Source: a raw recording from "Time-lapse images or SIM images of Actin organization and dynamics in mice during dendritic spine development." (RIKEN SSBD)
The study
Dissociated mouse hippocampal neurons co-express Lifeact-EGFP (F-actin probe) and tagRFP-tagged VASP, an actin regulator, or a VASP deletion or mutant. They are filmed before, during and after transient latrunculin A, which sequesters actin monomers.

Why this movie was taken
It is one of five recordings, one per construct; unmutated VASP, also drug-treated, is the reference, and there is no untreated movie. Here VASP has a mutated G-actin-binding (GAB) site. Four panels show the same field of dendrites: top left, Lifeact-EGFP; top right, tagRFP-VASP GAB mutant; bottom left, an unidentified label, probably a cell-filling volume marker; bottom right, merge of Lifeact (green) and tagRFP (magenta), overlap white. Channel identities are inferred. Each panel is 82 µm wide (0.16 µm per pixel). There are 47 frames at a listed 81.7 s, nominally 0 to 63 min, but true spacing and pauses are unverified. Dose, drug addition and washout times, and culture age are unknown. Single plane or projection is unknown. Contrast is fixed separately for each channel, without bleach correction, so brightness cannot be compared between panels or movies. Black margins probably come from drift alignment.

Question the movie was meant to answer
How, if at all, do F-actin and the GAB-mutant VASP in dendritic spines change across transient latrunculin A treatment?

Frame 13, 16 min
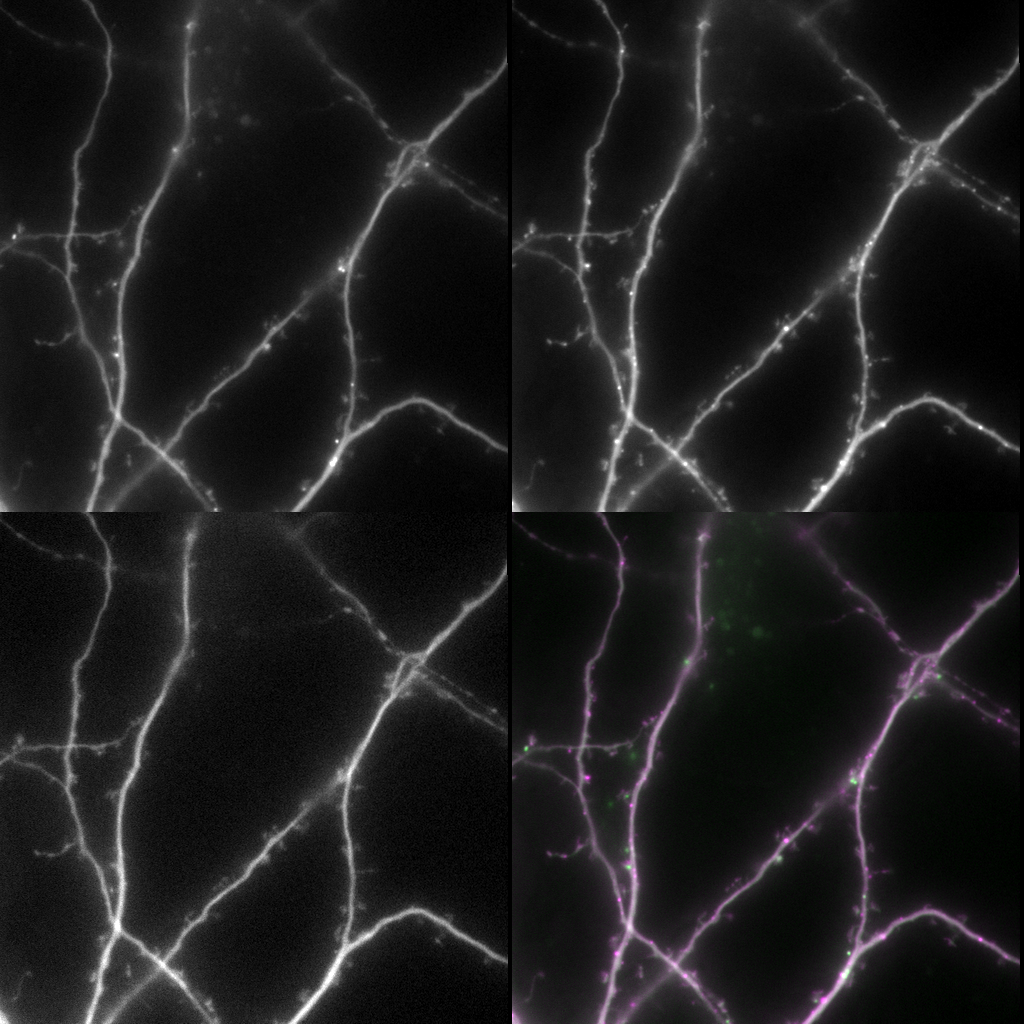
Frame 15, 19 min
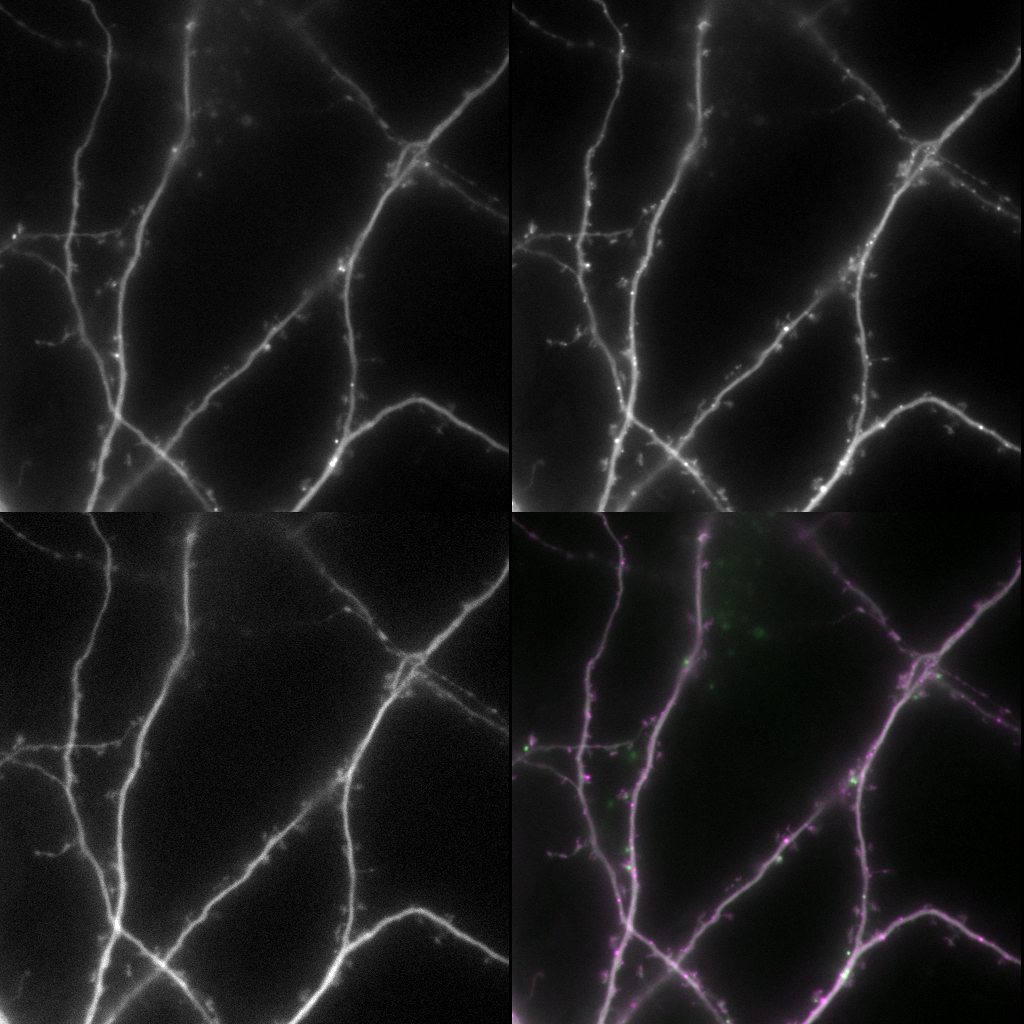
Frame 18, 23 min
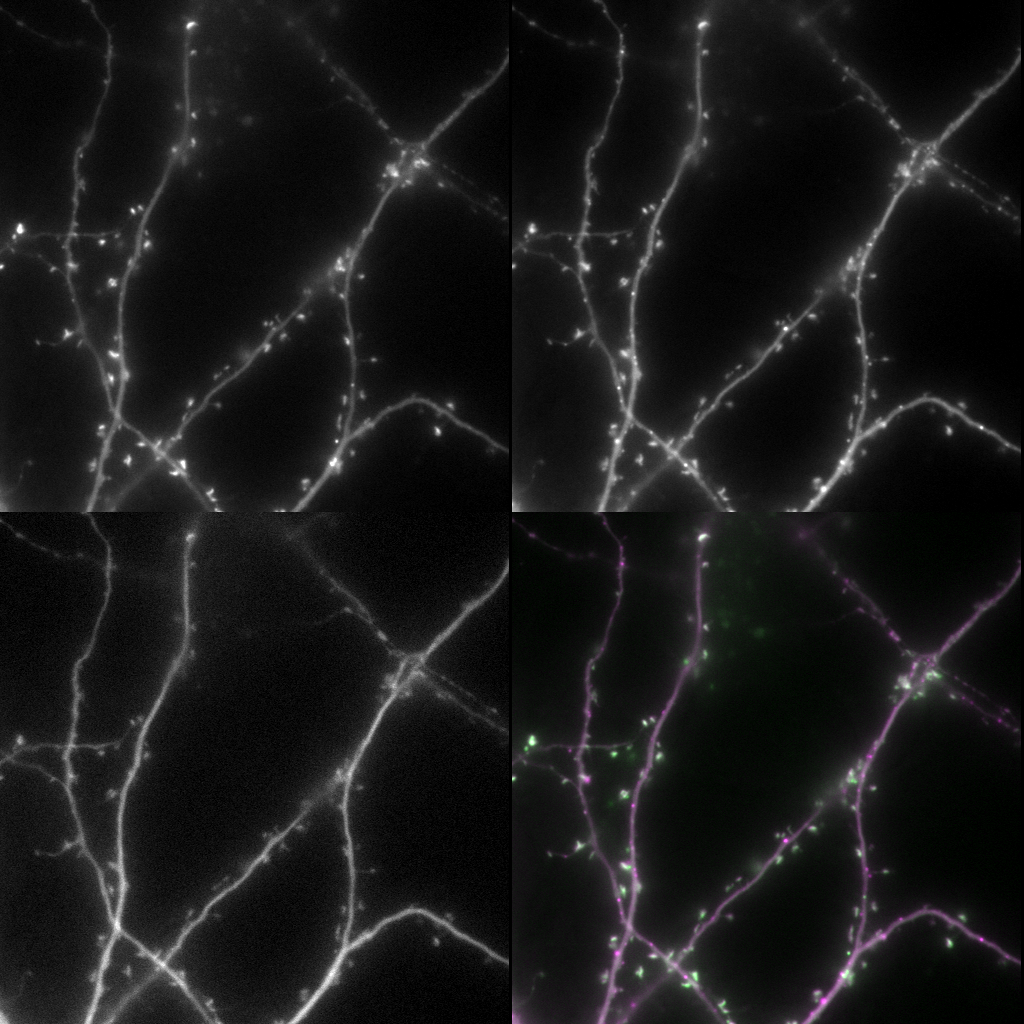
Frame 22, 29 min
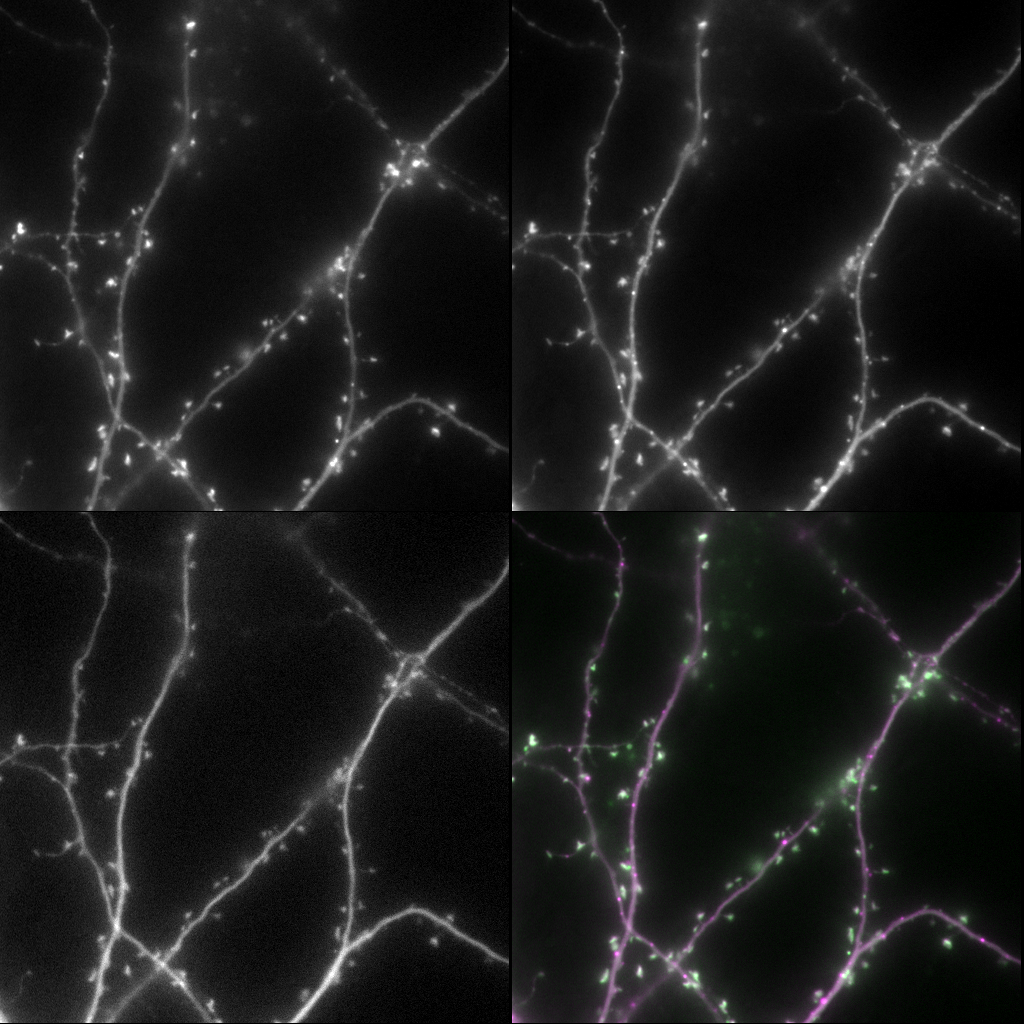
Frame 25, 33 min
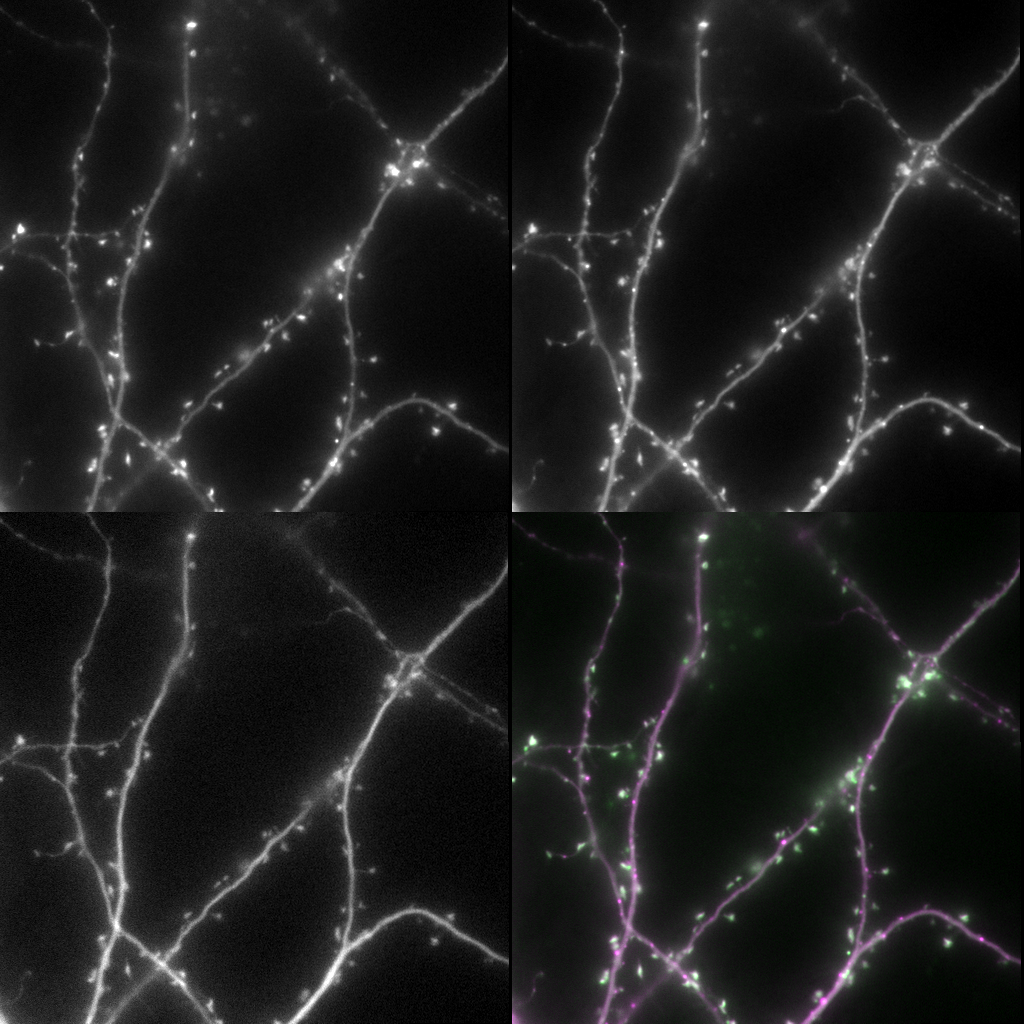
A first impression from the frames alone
GAB-mutant VASP returns to heads ahead of most F-actin, overshoots, then relaxes. Measured in the notes: mutant excess over the probable volume marker edges up by 19 min, passes its pre-drug level at 21 min and peaks at 22 min, when Lifeact has made about a third of its rise. It then declines as heads refill. A VASP that should not bind G-actin therefore loads before abundant filaments exist. Inference: it may bind EVH1 partners or the first new barbed ends, or ride in mixed tetramers with endogenous Ena/VASP, and be diluted as the network grows. Two ordinary causes could mimic part of the lead: sequential channel capture within a frame, and Lifeact held on abundant G-actin. Unmutated VASP also leads, so this is not specific to the mutation.

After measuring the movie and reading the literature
Mutant VASP briefly crowds spines as actin regrows
When nerve-cell spines rebuild their actin skeleton after a drug that dissolves it, a VASP that should not bind actin building blocks is briefly over-concentrated in most of the spine heads measured in one field, but it arrives at best a fraction of a frame ahead of the actin signal, far less clearly than normal VASP.

Latrunculin removes F-actin from these spines and shrinks the heads; after washout they brighten again between frames 16 and 22. The first reader said that GAB-mutant VASP returns ahead of most F-actin, overshoots and relaxes.

What failed comes first. The lead over actin is not resolved: 40 s, interval -39 to 104 s. R precedes Lifeact in 21 of 30 scorable heads, by a whole frame in 4, so sequential channel capture could account for it. The reader's 'third of its rise' set volume-normalised mutant against raw Lifeact; per volume, Lifeact is already 48-57% risen. Replicate cells, simultaneous capture, free tagRFP and a second actin probe are needed and cannot be had here.

What stands is the transient. The mutant-to-volume ratio goes from 0.96 to 1.28 of pre-drug in frames 15-17 and is 1.04 by frame 20. It exceeds the later level in 37 of 44 heads and the drug level in 32 of 44, but all three reference levels in only 25 of 44. It survives removal of saturated heads in the summed signal (1.21), not in the median (interval 0.96-1.48).

'Overshoots, then relaxes' is misleading. Mutant signal does not leave; the volume label catches up, after the mutant in 26 of 26 scorable heads. Hump size follows the volume lag (rho 0.58), and in heads with short lag it is a modest 1.12, in 11 of 14. Part of the effect is therefore arithmetic. Raw mutant nevertheless rises 1.39x while volume rises 1.08x.

The other fields give context. Unmutated VASP leads Lifeact in 61 of 63 heads, by 127 s. dEVH1 leads in 48 of 59 by 49 s, with a selection-dependent hump. With dCOCO added to the GAB mutant, 27 of 104 heads exceed drug level; in dEVH2, 2 of 95, with Lifeact first in nearly all. These two are imperfect controls, as their volume lags less, and dEVH2 heads do exceed later levels in 72 of 95.

Inferred and untested: binding to early filaments through EVH2, or mixed tetramers with endogenous Ena/VASP. The nearest paper opened, PMC11009352, shows that a GAB mutant still binds and bundles filaments in vitro; the live timing in spines is what remains new. That the mutation weakens early loading is suggested by 127 s against 25 s, in one field each, and may be cell variation.

Unknown projection, focus or axial colour shifts could contribute to the ratio and cannot be tested. The source paper was not found; it probably covers VASP timing. This is a real, modest and partly arithmetic version of a stronger wild-type behaviour.

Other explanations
1. Ratio effect of lagging volume. It explains the decline and part of the height (rho 0.58 with V lag; V lags Lifeact by about 110 s here, 10-29 s in the two null movies). It does not readily explain raw R rising 1.39x while V rises 1.08x. About 25% as main cause.
2. Sequential channel capture. Cannot explain unmutated VASP (127 s) since dCOCO (-9 s) and dEVH2 (-30 s) go the other way, if the order was the same. For the mutant's 25 s sub-frame lead it cannot be excluded.
3. Lifeact held on abundant G-actin. Reported to mask F-actin staining (PMC7717565). It would apply to all five fields; two show no construct lead. It can add to the lead; not excluded as a contributor, and not tested with another probe.
4. EVH1 partners. dEVH1 still leads in 48 of 59 heads, so EVH1 does not look required for a lead; its hump is selection-dependent. A contribution is neither shown nor excluded.
5. tagRFP brightness change: shaft R/V falls after frame 11 in all five movies. Opposite in sign to the hump; dividing by it inflates the mutant hump to 1.48, so that value is not used.
6. Projection, focus, display. Whether frames are planes or projections is unknown; no time averaging is recorded. Focus change or axial colour shift as heads swell could alter R/V, and cannot be tested; the same optics gave no hump in two fields. Static channel offsets (about 1 px) cannot make a transient alone but could as heads change shape. Clipping is not the cause but lowers the peak when removed (1.31 to 1.21). Gamma: 1.15 to 1.14.
7. Differences between cells: not excluded for any construct comparison.

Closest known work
NEAREST OPENED: PMC11009352: VASP with a mutated GAB site keeps filament binding and bundling, moderately reduced, in droplets in vitro. Same: a GAB mutant can still bind actin filaments. Left as new: the timing in living spine heads, a transient excess over volume in 37 of 44 heads.
PMC4543927 (opened): capping barbed ends displaces Ena/VASP from the cell edge; the tetramerisation motif is needed for polymerase activity; lamellipodin carries actin-binding-mutant VASP onto filaments in vitro. No spines, no washout kinetics.
PMC10917064 (opened): VASP binds barbed ends through FAB and monomers through GAB. Ubiquitin mimics and growth cones.
PMC9998662 (opened): EVL in dendritic filopodia needs EVH1 for tip enrichment. Different paralogue, no latrunculin passage found.
PMC7717565 (opened): Lifeact affinity for G-actin masks F-actin staining; a confound.
PMC5126706 (opened): VASP-profilin and memory; no kinetics in the passages read.
PMC2975223 (Lin 2010, VASP induces actin assembly in spines): not in the open collection; may be closer, not checked.

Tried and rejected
Strict off-shaft mask (24 heads): excess over pre-drug 1.15 [0.93-1.44] and over drug level 1.21 [0.95-1.42] not resolved, over later level 1.27 [1.08-1.54]; half-times useless. With 4 px there, 1.10 [0.94-1.39] over pre-drug; on the 44 heads the aperture matters little, 1.25-1.31. Dendrite-normalised values dropped because shaft R falls in all movies. Population half-times with a late plateau are unstable and not used. Volume-picked mutant heads: the sign tests hold (27 and 24 of 35) but the bootstrap intervals include 1. dCOCO per-head test against later level gave p=0.009 in a check with 61 of 104 heads, at a median ratio of 0.99; in a check it was 52 of 104. The dEVH2 peak in frames 8-12 belongs to the drug period. Per-head half-times are scorable in only 30 of 44 mutant heads.

